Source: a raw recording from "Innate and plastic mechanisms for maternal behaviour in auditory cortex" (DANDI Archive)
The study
Mouse pups away from the nest emit ultrasonic distress calls, and virgin females can learn to retrieve them while co-housed with a mother and litter. The authors image calcium in excitatory or inhibitory auditory cortex neurons of females during tones, pup calls and time-morphed calls, to ask how much call sensitivity is innate and how experience and oxytocin shape it.

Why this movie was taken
It is one of many recordings, a baseline from pup-naive virgin female NV37 (C57BL/6) before co-housing. Prototypical calls, with the most common interval between syllables, were played (session label lists 71b, j6a, 61f); sound times are not stored. In vivo two-photon imaging of a calcium indicator (type not recorded) in excitatory neurons; a cell brightens as calcium rises with firing. One grey panel, no scale. The excerpt is 230 frames over 58.62 s (about 3.9 frames per s), from raw frames 716-949 of 1220. A centred 5-frame (1.3 s) running mean and slight smoothing blur brief events; contrast is fixed. Fine flicker is photon noise. Motion and bleaching are uncorrected, so whole-field shifts may be movement. The clip was not chosen for its content and may be uneventful.

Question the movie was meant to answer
Which excitatory cells, if any, change in calcium while prototypical pup calls are played to a naive female, and when?

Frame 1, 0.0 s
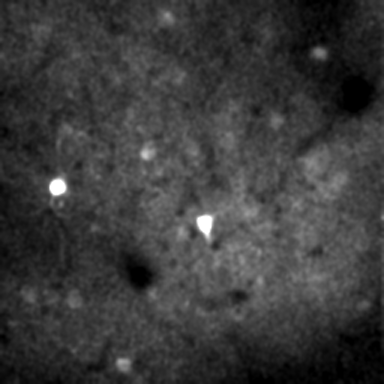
This is a patch of auditory cortex in a living naive female, where excitatory neurons carrying a calcium indicator sit in a mesh of axons and dendrites, the neuropil. When such a neuron fires, calcium enters through voltage-gated channels and the indicator brightens within a fraction of a second, then fades over roughly a second or more as pumps clear the calcium. Pup calls reach these cells through the thalamus and local circuits, with inhibition limiting their spikes; in other work, naive females' responses are often weaker or less reliable than mothers'. The recording asks which cells a prototypical call rhythm can drive before any maternal experience.

At this moment most somata barely rise above the diffuse neuropil glow, as expected if firing is sparse and resting calcium low. A handful are moderately bright, and two are saturated: a compact round cell and a teardrop-shaped one tapering into a process, probably a dendrite. One frame cannot separate firing from heavy indicator expression or chronically high calcium, and clipping would hide further rises in those two. The unlabelled dark gaps are probably blood vessels, which exclude indicator, and serve as landmarks for brain movement. No response can be claimed yet; dim cells that brighten alone would be the most convincing evidence.

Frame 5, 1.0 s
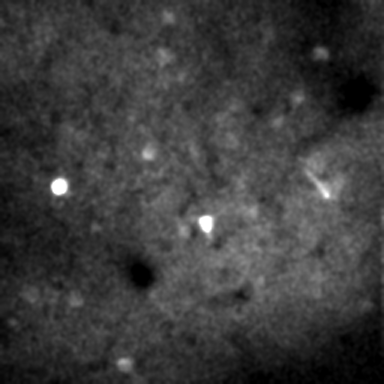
Several neurons and neurites change calcium within this first second, while most of the tissue around them keeps its pattern. A straight process, probably a dendrite, lights up from about 0.3 s beside the brighter neuropil patch near the large vessel. Two dim somata start to brighten at about 0.5 s, one near that vessel and one in the neuropil farther away. Calcium entry during spiking would produce such separate, local rises, although their near-joint start leaves a slight focus change possible until each decays on its own.

The two brightest cells change in the opposite direction in their fine parts. The teardrop cell loses the tip of its tapering process while its soma stays saturated, and the fine ring and fibre below the round cell fade. Thin dendrites, with much membrane for their volume, often clear calcium before the soma, so both cells may be recovering from bursts that began before the clip. Clipping hides any fall in the somata themselves. Somata and vessels move together by only about a pixel, so brain movement is small.

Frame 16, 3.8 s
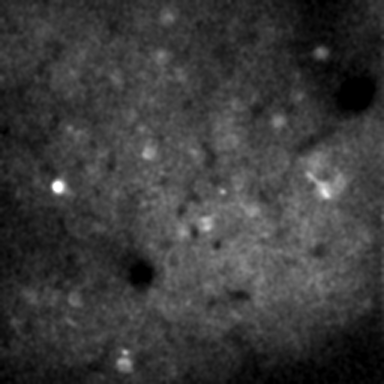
A short burst in one excitatory neuron is now rising and falling, and others are clearing calcium. The soma that emerged in the neuropil far from the large vessel peaks near 1.8 s and has lost about half its brightness by 3.8 s, keeping its place. The dim soma near the large vessel follows a briefer course, peaking near 1.5 s and fading within a second. The process near the vessel also peaks near 1.5 s, then dims. Fast rises with slower, unequal falls fit spike-driven calcium entry and clearance better than tissue drifting through focus.

The teardrop cell leaves saturation at about 2.6 s and fades to a patchy glow, and the round cell's saturated area shrinks. Both are probably clearing calcium from bursts that began before the clip. A curved fibre in the brighter neuropil flashes at 2-3 s, a small spot near the teardrop cell peaks near 2.6 s, and a spot beside the lowest bright soma is still rising. These are probably neurites of cells outside the plane.

The other moderately bright somata stay nearly constant, so firing is confined to a few cells.

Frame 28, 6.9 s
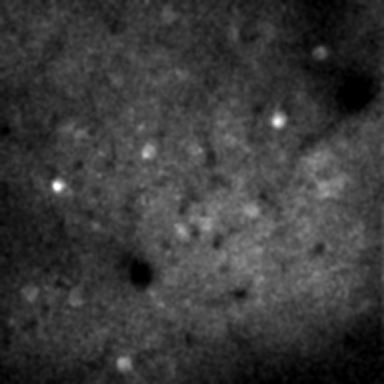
Another excitatory neuron now gives a strong sign of firing. A round soma between the centre of the patch and the large vessel brightens slightly at about 4 s, holds steady, then climbs steeply from about 6.2 s, keeping its place and outline while nearby somata and vessels show no matching jump. Calcium entering during a burst of spikes explains this well, though its decay has yet to be seen. The running mean blurs the onset by about half a second. Without sound times, a call response and spontaneous firing are equally open.

Older signals are being cleared. The process near the large vessel fades gradually over the interval, the teardrop cell dims further, and the soma that peaked at 1.8 s is almost back to the neuropil level. The spot beside the lowest soma peaks at 4.1 s and is largely gone by about 6 s, a neurite-like transient. The round cell stops dimming and brightens slightly near 6 s, perhaps with a few more spikes. Most other somata show no transient, so activity here is sparse.

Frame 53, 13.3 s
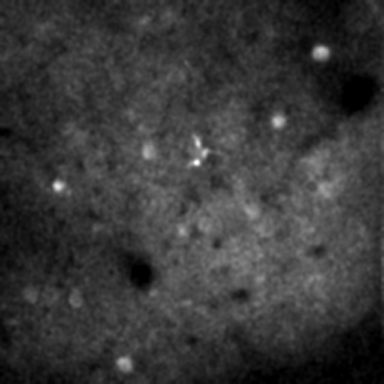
Several excitatory neurons now fire at different times rather than as one synchronous population. The soma that lit up at about 6.4 s peaks near 7.9 s, then fades over more than five seconds while keeping its outline. That fast rise and slow fall confirm a calcium transient; a small second rise near 12 s suggests that some continued spiking lengthens the tail. The round cell dims by 7.9-9.0 s and surges again by 10.2-11.3 s, so it is probably firing repeatedly rather than merely overexpressing indicator. A soma beside the large vessel, dim until 11.3 s, then brightens through 13.3 s.

Neurites flash too. The curved fibre seen at 2-3 s flashes again near 8 s, the straight process near the large vessel has a second transient peaking at 10.5 s, and spots beside the lowest soma peak at 10.5-11 s. A branched piece, probably dendrite, lights up at 13.3 s. Because these structures brighten in place more than once while somata and vessels stay put, they are more likely active neurites of cells outside the plane than tissue moving into focus. Whether any followed a call remains unknown.

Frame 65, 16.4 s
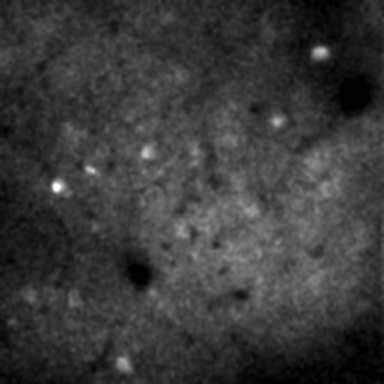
The network stays sparse and asynchronous, with calcium rising in one neuron or neurite while falling in another. The branched piece of probable dendrite fades to near background by 14.8 s, completing a brief transient. A short process near the round cell appears faintly at 13.8 s, peaks at about 14.8-15.4 s and then fades. Meanwhile the round cell dims until about 15.4 s, then surges to saturation by 16.4 s. Because the two are out of step, the process probably belongs to another neuron, although a local dendritic event is possible. Two fainter fibres also flash and fade while somata and vessels hold their places, supporting calcium entry over drift. The one across the brighter neuropil is the curved fibre that flashed near 8 s; the other lies toward the lowest soma.

The soma beside the large vessel peaks at about 14.8 s, stays bright until 15.4 s and then eases. The round cell's renewed rise strengthens the case for repeated firing, perhaps in bursts, but recurrence alone cannot tie it to calls.

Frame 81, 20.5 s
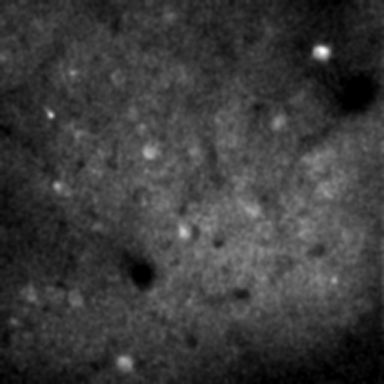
The round cell now clears the calcium from its latest burst while other neurons take their turn. Its soma stays near saturation until about 17.2 s, then fades to a modest glow by 19.2-20.5 s and keeps its place, completing another transient and fitting repeated firing separated by quiet spells. The short process beside it is nearly gone by about 17.7-18.4 s.

A soma bordering a small dark gap in the central neuropil starts to brighten around 18.4 s, peaks near 19.2 s and is already declining by 20.5 s. This rise and fall, with its neighbours steady, points to a short burst of spikes. By 20.5 s the bright soma beside the largest vessel also rises, and two tiny spots, probably neurites, appear far apart.

The landmarks shift only slightly, too little to explain such separate time courses. Activity passes among a few cells without a shared onset; calls could drive some of it, but so could ongoing spontaneous firing.

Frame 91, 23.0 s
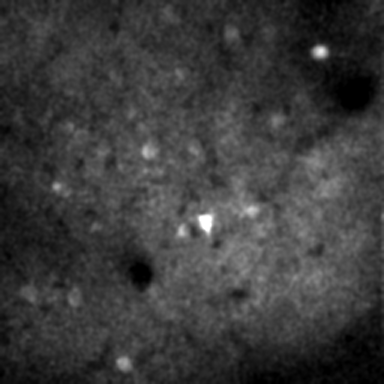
The wedge-shaped excitatory neuron, the same cell as the teardrop that was bright at 0 s, now probably fires a new strong burst. Just across the small dark gap from the soma that fired near 19.2 s, its cell body is indistinguishable from neuropil until 21.8 s, appears patchy at 22.3 s and saturates by 23.0 s. Its tapering outline suggests a pyramidal neuron with the base of a dendrite. The running mean could stretch an abrupt onset into this ramp, and clipping hides the true peak.

The soma across the gap stays moderate, so the two cells do not rise together despite their closeness. At the edge of the patch, beyond the soma beside the largest vessel, another dim soma brightens from about 21.2 s, peaks near 22.8 s and is barely starting to fall. Its steady surroundings make weak firing more likely than refocusing. The two tiny neurite spots fade by about 21.8-22.3 s, completing brief transients, and the soma beside the largest vessel eases slightly.

The wedge's rise is large and isolated, which points to spiking, but its decay has yet to be seen.

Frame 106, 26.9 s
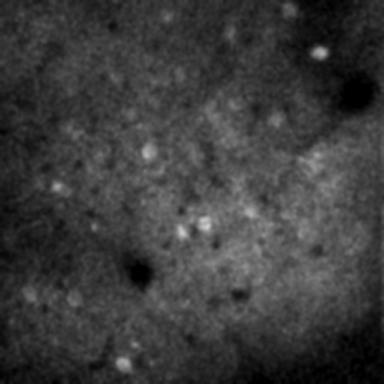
The wedge-shaped neuron clears the calcium from its burst, which confirms last interval's rise as a transient. It stays saturated through about 24 s, then falls to a moderate glow by 26.9 s while keeping its place. Its tapering base fades first, as it did at the start of the clip, and the soma ends rounder, with a mottled, ring-like interior, probably because the indicator is mostly outside the nucleus. Its partner across the dark gap dims until about 24.8 s, then brightens modestly to a peak near 26.4 s as the wedge falls, so the two remain out of step.

The round cell fires again, more weakly than before: it rises from about 22.8 s, peaks near 24.1 s and fades by 25.3 s. A soma toward the brighter neuropil peaks modestly near 23.6 s, close to the round cell's rise. Farther along, a short process, probably a dendrite or axon of a neuron outside the plane, appears at 24.3 s, peaks at 25.1-25.6 s and is gone by 26.9 s. The soma beside the largest vessel also eases.

By 26.9 s a dim soma at the margin of the patch beyond that vessel has brightened, and a spot beside the lowest soma emerges. The two modest rises near 24 s are not matched across the patch, so nothing here marks a call.

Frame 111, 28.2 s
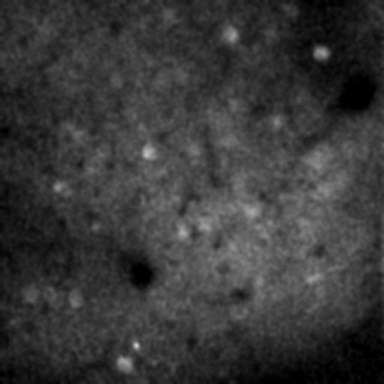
The wedge-shaped neuron continues to clear its burst calcium, and its partner across the dark gap falls from its smaller rise at 26.4 s. Both approach neuropil level between 26.9 and 28.2 s, while a nearby central soma holds steady, so ordinary clearance in each cell explains the paired dimming. Two falls that follow rises seconds apart are not evidence of coordinated activity. A dark channel beside the pair, probably a small vessel, looks a little longer, so a slight focus change may add to it.

The dim soma at the margin of the patch peaks near 27 s and begins a slower fall, the shape of a small calcium transient. The spot beside the lowest soma peaks around 27.6-27.9 s while that soma stays steady, so it is probably a neurite carrying its own calcium transient. The edge soma that brightened weakly at 22.8 s rises again from about 26.9 s, more strongly, so repeated firing is plausible, though this decay is still to come. By 28.2 s the curved fibre in the far neuropil flashes once more, as it did near 8 and 15 s, which favours an active neurite over refocusing.

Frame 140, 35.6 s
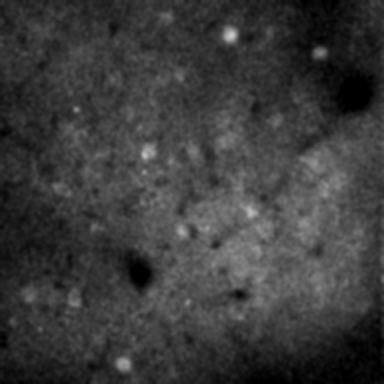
A previously faint excitatory neuron probably fires twice in quick succession near the small vessel in the lower neuropil. At 28.2 s its soma is barely a ring, as expected when indicator is excluded from the nucleus. By 29.4 s it brightens with a short tapering process, peaks near 30.2 s and drops by 31.2 s. It then brightens again to a smaller peak near 32.8 s and fades to background by about 35 s, while the adjacent vessel holds its place. That course fits spike-driven calcium entry and clearance, renewed by a second, weaker burst.

The edge soma fades by 30.7 s, stays low through 33.0 s, then brightens more strongly, peaking near 35.1 s and easing by 35.6 s. This supplies the missing decay and makes repeated firing likely. The soma beside the largest vessel dims instead, so the two are not driven together.

The curved far fibre fades by 30.7 s and the spot beside the lowest soma by 29.4 s, both consistent with brief neurite transients. Most other somata stay close to their resting level. Nothing yet marks a shared call response.

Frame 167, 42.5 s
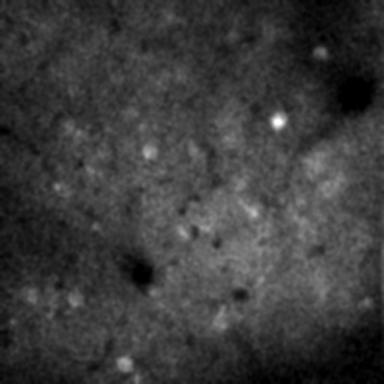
Two distant excitatory neurons rise within the same 1.3 s. Between 35.6 and 36.9 s, a soma in the brighter central neuropil lights up with two opposite thin processes, probably dendrites, while a triangular soma on the far side of the smaller dark vessel becomes a bright ring, fitting indicator kept out of its nucleus. Their neighbours stay steady, so firing explains this better than movement. A short fibre below the triangular soma and two separate spots also flash near 37.6 s. A common call is possible, but so is chance.

The central cell's processes fade by 37.9 s while its soma stays bright until about 40.2 s. Thin dendrites, with more membrane per volume, often clear calcium faster. The triangular cell declines from 37.9 s, pauses at 38.7-40.2 s, perhaps with a few more spikes, then fades. The edge soma decays by 40.2 s, completing its stronger transient.

Between 41.7 and 42.5 s, the soma that first fired at 6.4 s surges to saturation again, so it too is recurrent. The neuron by the small vessel in the lower neuropil, which fired at about 30 s, brightens at the same time. Its renewed rise in the same place fits firing.

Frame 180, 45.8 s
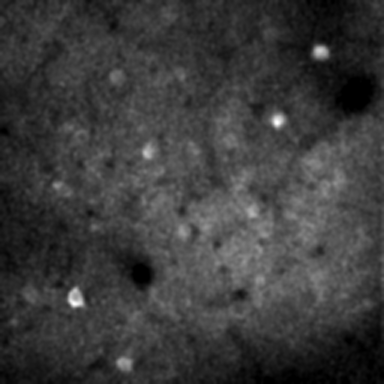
The triangular, probably pyramidal neuron that became a bright ring near 37 s has just begun a second, stronger burst. Its soma is back near its resting glow by 44.8 s, starts to rise at about 45.3 s and nears saturation by 45.8 s, with a bright rim around a dimmer core, as expected if the indicator is mostly outside the nucleus. Nearby vessels and somata show no matching jump, so spike-driven calcium entry is most likely; its peak and decay are yet to be seen.

The soma beside the largest vessel begins rising earlier, around 44 s, so it fires again after its bursts near 15 and 21 s. The soma that first fired at 6.4 s stays saturated to about 44.0 s before easing. These staggered onsets argue against one shared drive, though calls with different delays remain possible.

The neuron by the small vessel in the lower neuropil peaks near 43.0 s and fades by about 44.3 s, completing a shorter second transient. A distant, faint ring-like soma emerges from 44.8 s; it could be firing weakly or coming slightly into focus.

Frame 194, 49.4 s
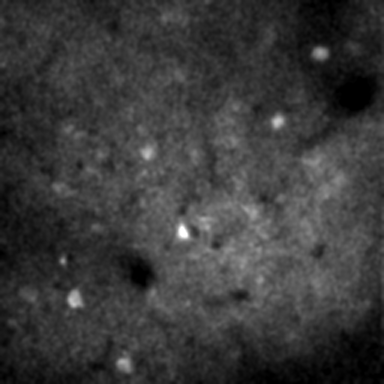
The triangular neuron completes its second burst while another excitatory cell begins one. The triangular soma peaks around 46.3-47.1 s, when a thin process at its upper corner, probably a dendrite, is faintly visible. Its calcium then clears to a moderate glow by 49.4 s, confirming the transient; the bright rim evens out as the signal falls. The round cell, quiet for twenty seconds, gives a small, brief rise peaking near 46.3 s. The soma that first fired at 6.4 s keeps fading, and the one beside the largest vessel peaks near 46 s and declines.

A soma bordering the small dark gap, one of the pair active at about 19-27 s, brightens modestly near 47 s, dims by 48.6 s, then saturates by 49.4 s. Its neighbours show no matching jump, so renewed firing is likely, though its decay is still to come. A short neurite nearby flashes at 46.8-47.9 s. Faint strands appear across the gap from about 48.1 s, where the wedge-shaped neuron lies, and are probably its upper edge and processes. A spot beyond the triangular cell peaks near 49.1 s, probably a neurite.

The distant ring-like soma peaks near 45.8 s and disappears by about 47 s, a brief event that could be weak firing or refocusing. Firing remains staggered, with no sign of a shared call response.

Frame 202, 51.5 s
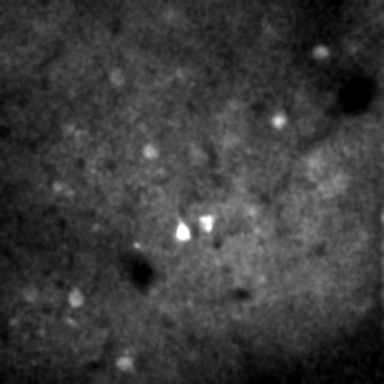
Both excitatory neurons flanking the small dark gap are now in strong, overlapping bursts, though they do not start together. The first stays saturated from 49.4 s, and by 50.4 s its tapering tip extends into a thin process, probably a dendrite sharing the calcium rise. Its partner is only a faint bar with fine strands until about 50.2 s, then fills in as a wedge and saturates by about 51 s, one to two seconds behind. Shared input with different delays, or a local connection, could explain the overlap, but so could chance, since these cells were out of step earlier.

The soma that first fired at 6.4 s also gives a smaller new rise from about 50.7 s, peaking near 51.7 s on the tail of its last burst. The faint distant ring-like soma reappears over the same second, and a spot beside the lower vessel brightens. A wider common input is therefore possible, but three somata rising together is not unusual among cells that fire this often.

The triangular neuron keeps clearing calcium, and the spot beyond it is gone by 50.2 s, a brief neurite-like transient. Most other somata stay steady, so the overlap involves a few cells rather than the whole patch.

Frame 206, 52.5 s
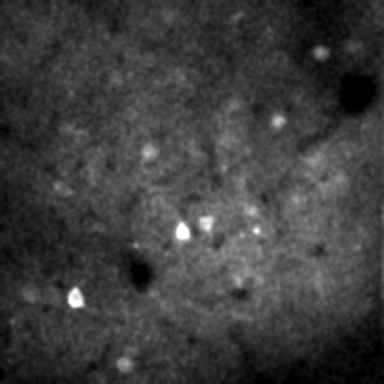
The triangular neuron fires a third burst, about six seconds after its second and after a weaker one near 37 s, so its activity, like the round cell's earlier, is recurrent. Its soma is moderate at 51.5 s, climbs from 51.7 s and nears saturation by 52.5 s, again with a bright rim around a dimmer core where the nucleus probably lies. The pair by the small dark gap now diverges: the first cell stays saturated, while its wedge-shaped partner falls to a moderate glow by 52.5 s. That decay supports a shorter burst in the partner and weakens the case for one sustained local drive. The soma that first fired at 6.4 s is also falling from its small rise.

Two spots in the brighter neuropil emerge from about 51.7 s, one becoming intense, probably active neurites. A short dash far away, near the edge of the patch, appears at about the same time, so a slight change in focus may contribute to these small structures. It cannot easily explain the triangular cell's much larger rise. Timing alone cannot link this burst to a call.

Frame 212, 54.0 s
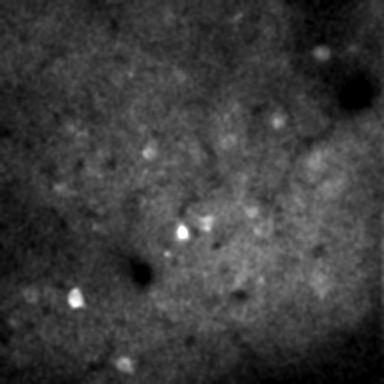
The active neurons are now mostly clearing calcium, and no new soma begins a clear burst. The triangular neuron stays near saturation until about 53.2 s, then eases slightly by 54.0 s as its rim and core even out, the same pattern as after its burst at 46 s. That early decline supports a third transient, although most of the decay is still to come. Beside the small dark gap, the first cell's saturated area shrinks slowly, so calcium is probably falling beneath the clipping; its wedge-shaped partner dims a little more, then levels off at a patchy glow. The soma that first fired at 6.4 s continues to fade.

The intense spot in the brighter neuropil fades steadily and is much weaker by 54.0 s, completing a transient of about two seconds that fits an active neurite. A faint ring beside it could be a quiet soma or refocused neuropil. Another small spot, between the first cell and the lower vessel, appears from about 53.0 s and persists, probably another neurite. Small vessels still change outline slightly, so refocusing may contribute to these small spots.

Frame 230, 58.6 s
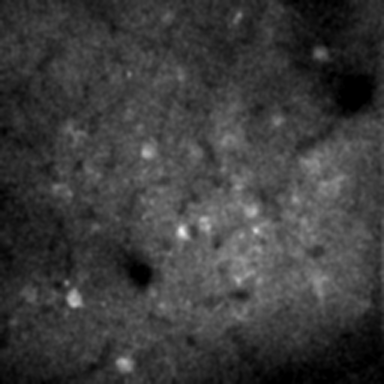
The last strong bursts wind down as the excitatory neurons clear their calcium. The triangular neuron falls steadily to a moderate glow by about 57.9 s, completing its third transient, and the first cell beside the small dark gap drops out of saturation by 56.8 s and then levels off, perhaps through slow clearance or residual spiking. Its wedge-shaped partner holds a patchy glow until dimming slightly at the end, while the soma that first fired at 6.4 s fades close to its resting level. The spot near the lower vessel vanishes between 55.5 and 56.3 s, a neurite-like transient of about three seconds.

By 58.6 s several small spots and a short branched piece emerge in the brighter neuropil, with another spot near the triangular cell from 57.9 s. The intense spot of 52.5 s is among them, together with the distant dash at the edge of the patch. The same set returning together may be neurites driven as a group, or tissue coming back to the same slight change in focus; the clip ends before a decay could decide.

Over the whole excerpt, a small set of naive neurons fires repeatedly and mostly out of step. Without sound times, none can be called call-responsive or unresponsive.

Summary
Excitatory neurons of naive auditory cortex admit calcium when they spike. The indicator reports each burst as a fast rise and a fade over seconds as the calcium is cleared. Over 58.6 s about a dozen somata brighten, mostly out of step, while most stay dim.

Activity recurs in the same cells. The round cell is bright at 0 s, peaks near 11 and 17 s, then only weakly near 24 and 46 s. The soma between the patch centre and the large vessel fires at 6.4 s and again at 42 s, with a smaller rise near 51.7 s. The soma beside the large vessel brightens by 13.3 s, again near 21 s and near 46 s. The edge soma rises at 23, 28.5 and 35 s, each time more strongly. The triangular, probably pyramidal neuron is quiet until about 36 s, then bursts near 37, 46 and 53 s. The wedge-shaped neuron is the teardrop cell of the first frames and fires before or at 0 s, at 22-23 s and at 51 s. Neurites also flash briefly, and some do so repeatedly. The tissue moves by less than one pixel, and its background pattern barely changes, so most changes are calcium rather than drift; small depth shifts leave a few faint appearances uncertain.

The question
The movie answers this partly. It shows which cells change and when, but not whether calls drive them. The clearest onsets are the soma that fires at 6.4 and 42 s, the round cell (9.5 and 15.6 s), the soma beside the large vessel (12 and 44 s), the first soma beside the gap (18 and 49 s), its wedge-shaped neighbour (22 and 50.5 s), the edge soma (27 and 33.5 s), and the triangular neuron (36, 45.3 and 51.5 s). The triangular and central somata rise together at 35.6-36.9 s, and a few cells overlap near 51 s. Yet no more than three of twelve traced somata rise within any one second, no more than expected if their timing were unrelated. A shared, patch-wide call response is therefore not apparent, although calls could drive different cells at different times. Without sound times, evoked and spontaneous firing cannot be separated. Somata that stay steady cannot be called unresponsive, since small responses may be lost in noise and smoothing.

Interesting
1. The gap pair twice repeats an order: the first soma starts before the wedge by about four seconds near 18-22 s and by one to two seconds near 49-51 s. This could reflect a slow local sequence or chance. Confidence is low: the first soma also brightens near 26 s, after the wedge, and near 47 s, before its own strong burst, and the wedge is bright alone at 0 s. Longer recordings with shuffled-time tests, then single-cell stimulation, would test it.

2. The active set changes: the round cell's bursts shrink through the clip, while the triangular neuron's appear late. Changing brain state, adaptation or different call exemplars could cause this. Confidence is high that activity changed, because the surrounding tissue pattern stays steady, and low on cause. Pupil tracking and logged sounds would separate these.

3. Neurites flash without an obvious active parent soma, notably the branched piece at 13.3 s and a curved fibre that flashes near 2.5, 8, 15 and 28.5 s. They may belong to out-of-plane neurons or carry local dendritic events. Confidence is high that the repeated ones are real transients and low on origin. Sparse labelling with fast multiplane imaging of soma and dendrites would tell.

